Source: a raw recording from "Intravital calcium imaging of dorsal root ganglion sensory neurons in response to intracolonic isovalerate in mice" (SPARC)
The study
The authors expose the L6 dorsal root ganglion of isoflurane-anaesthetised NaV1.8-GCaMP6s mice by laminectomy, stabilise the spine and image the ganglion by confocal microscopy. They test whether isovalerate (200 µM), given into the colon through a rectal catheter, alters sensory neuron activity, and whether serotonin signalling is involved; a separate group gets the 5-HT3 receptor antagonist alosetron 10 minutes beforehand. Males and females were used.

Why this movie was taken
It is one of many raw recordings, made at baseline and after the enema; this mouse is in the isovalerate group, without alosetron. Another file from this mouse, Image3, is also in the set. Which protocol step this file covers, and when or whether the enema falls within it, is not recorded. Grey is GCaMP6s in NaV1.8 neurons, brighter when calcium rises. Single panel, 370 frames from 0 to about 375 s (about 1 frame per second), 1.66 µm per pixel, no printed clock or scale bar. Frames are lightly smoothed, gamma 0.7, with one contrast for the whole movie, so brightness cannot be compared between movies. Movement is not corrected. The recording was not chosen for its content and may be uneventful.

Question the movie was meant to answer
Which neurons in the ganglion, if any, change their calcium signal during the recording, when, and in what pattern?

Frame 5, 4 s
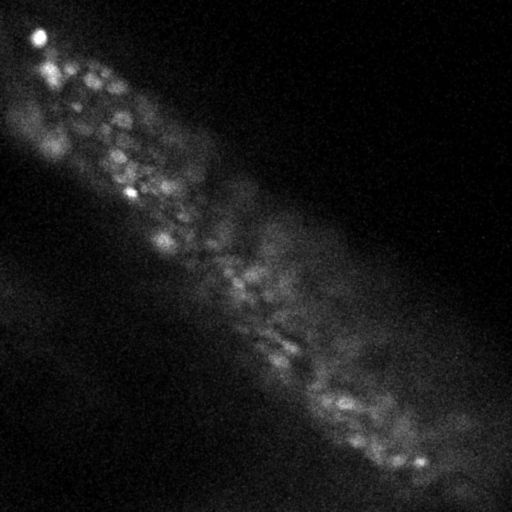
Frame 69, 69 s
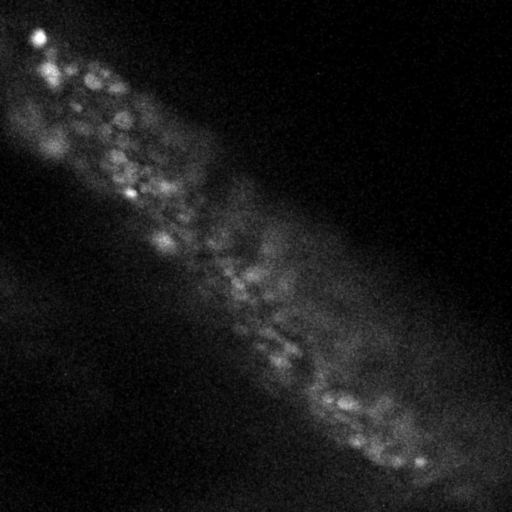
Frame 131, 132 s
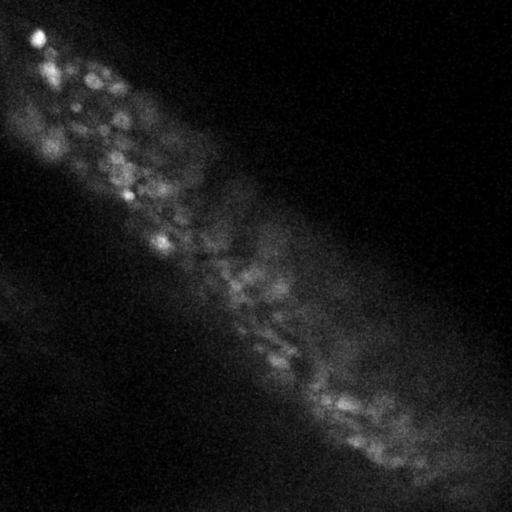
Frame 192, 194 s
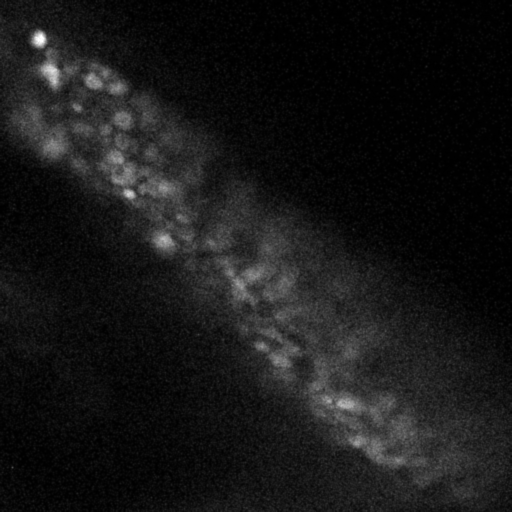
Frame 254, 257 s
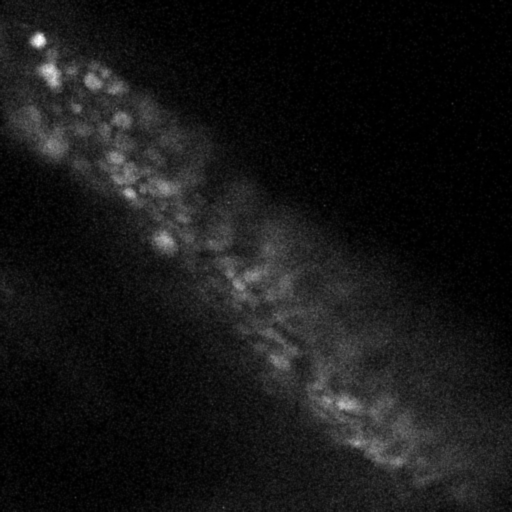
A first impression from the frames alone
One coordinated two-wave calcium response in more than twenty scattered NaV1.8 neurons. Seen: between about 133 and 175 s many separate somata raise GCaMP6s signal, with population peaks near 149 and 162-164 s. Before and after, rarely more than two or three are active together. The tissue hardly moves and cells do not dim in exchange. Inference: widely spaced neurons probably share a peripheral drive, such as two colonic or bladder contractions, rectal distension by catheter fluid, or a body movement. The double peak suits a phasic mechanical event better than a single slow chemical exposure, but the enema time is unknown, so a chemical cause is not excluded.

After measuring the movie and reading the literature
Many ganglion spots brighten together as breathing falters
In one recording from an anaesthetised mouse, 35 cell-sized spots in a spinal sensory ganglion brightened in two overlapping bursts within about 40 seconds, while the regular breathing movement was interrupted once for about 13 seconds; what caused either was not recorded.

What cannot be said comes first. No pressure, EMG, enema time, afferent labelling or saline control comes with this file, so the cause of the event is untested and I leave the first reader's interpretation at 'cannot tell'.

The observation itself holds. Of 44 active cell-sized spots in this L6 ganglion, 35 were active between frames 132 and 173, with 13 together at frame 149 and 21 at frame 162. Shuffling each trace in time never gave more than 9. A rerun with other settings gave 19. Spots rose by a median of 163%, their surroundings by 20%, and 58 non-responding spots stayed near zero. Two of the 35 did not clear twice their surround, the lower-ganglion background rose by up to 21%, and spots are not proven single neurons. The frames show the bursts directly. Fifteen spots joined both waves, so the second is not a plain repeat.

The first reader's 'hardly moves' needs a qualification. Each frame is scanned over a second, so a breath shifts only some rows, and row-by-row registration recovers 165 breaths with one interruption, frames 132.6 to 145.7. A stricter reading leaves one weak stroke within it. This overlaps the event but does not order it: two lead spots start at frame 132, before any breath was missed, 12 of 35 start inside the gap, and 19 start after breathing resumed. Whether the animal stopped breathing, strained or shifted is not shown. Breathing was faster afterwards, but the drift is gradual, and Image3 of the same mouse drifts more without a gap, so I give it no weight.

Population events are not special to this file. Three of five other movies have one above the shuffle null, one of them in an alosetron-group mouse, where an image shift coincides with it; one is marginal and one has none. The two events in Image3 have no breathing gap.

I favour a mechanical event in pelvis or trunk (0.55) over the chemical (0.2) or somatic movement (0.17), as inference only. The dataset reports greater DRG activity with isovalerate in males; the probable paper could not be opened. The nearest paper opened, PMC6513768, shows many L6 afferents answering colorectal distension ex vivo. What remains new is one overlap of such a discharge with interrupted breathing movement, not repeated in Image3. Enema timing, pressure, EMG and a saline control would decide.

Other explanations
1. Isovalerate through enterochromaffin serotonin: 0.2. For: dataset's conclusion in males. Against: abrupt double peak; events in an alosetron movie and twice in Image3, but those movies' protocol steps are also unknown, so none of them excludes it.
2. Somatic L6 afferents driven by body movement or lighter anaesthesia, or direct traction on the ganglion: 0.17. For: changed strokes and an image shift with the 15-1c event. Against: displacement is about 1 px, no larger than ordinary breaths; breath-triggered calcium was not tested.
3. Focus or registration artefact: 0.03. Against: soma 1.63 versus surround 0.20; flat non-responders. For: 14-21% rise in lower background, 2 of 35 ROIs fail the twofold test.
4. Chance overlap: 0.01 (21 versus null maximum 9).
5. Coupling inside the ganglion without outside drive: 0.04, not tested.

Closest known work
Nearest opened: PMC6513768 (passages), ex vivo GCaMP6f imaging of 791 mouse colorectal afferents, 90.8% in L6, responding to distension or luminal shear. Same: many L6 somata can answer a mechanical colorectal stimulus. Different: controlled stimulus, isolated tissue. Left as new: an event of unrecorded cause in vivo that overlaps an interruption of breathing movement, seen once.
PMC13257258 (opened, passages): review of the probable source; counts only.
PMC11017743 (opened, passages): spontaneous L4 DRG activity in vivo; notes that imaging allows study of coordinated firing and that breathing makes artefacts.
PMC6824308 (opened, passages): intracolonic agonists and visceromotor responses; no in vivo DRG imaging in passages seen.
PMC3791392 (not opened, abstract): stretch-activated colonic afferent endings ex vivo.
Two searches on respiratory change with visceral stimulation found no match; not proof of absence.

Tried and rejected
Rejected: chance overlap, repeated frames, general focus or brightness change as the main cause, breathing gap as a necessary partner of population events (Image3), faster breathing as evidence (Image3 drifts too). Could the processing have made it? The movie is one optical plane without projection or averaging by us, but frames are smoothed, 8-bit, gamma-coded and saturated at some pixels (up to 165 in frame 1), so dF/F values are approximate; synchronous events in separate spots are also visible in the frames themselves. The three-frame median blurs onsets by about 1 s. ROIs were picked from maxima of the same movie, which favours active spots; the shuffle keeps each trace, so the synchrony does not come from that choice. The breathing template is a median over about 27 frames and could absorb slow displacement; upper quiet rows show the same missing strokes. 11-2d and 15-1c breathing was unreadable. First detector had the wrong sign; a check gave no output; a gap at 364.8 in a check vanished with robust fitting. Not tested: breath-triggered calcium.

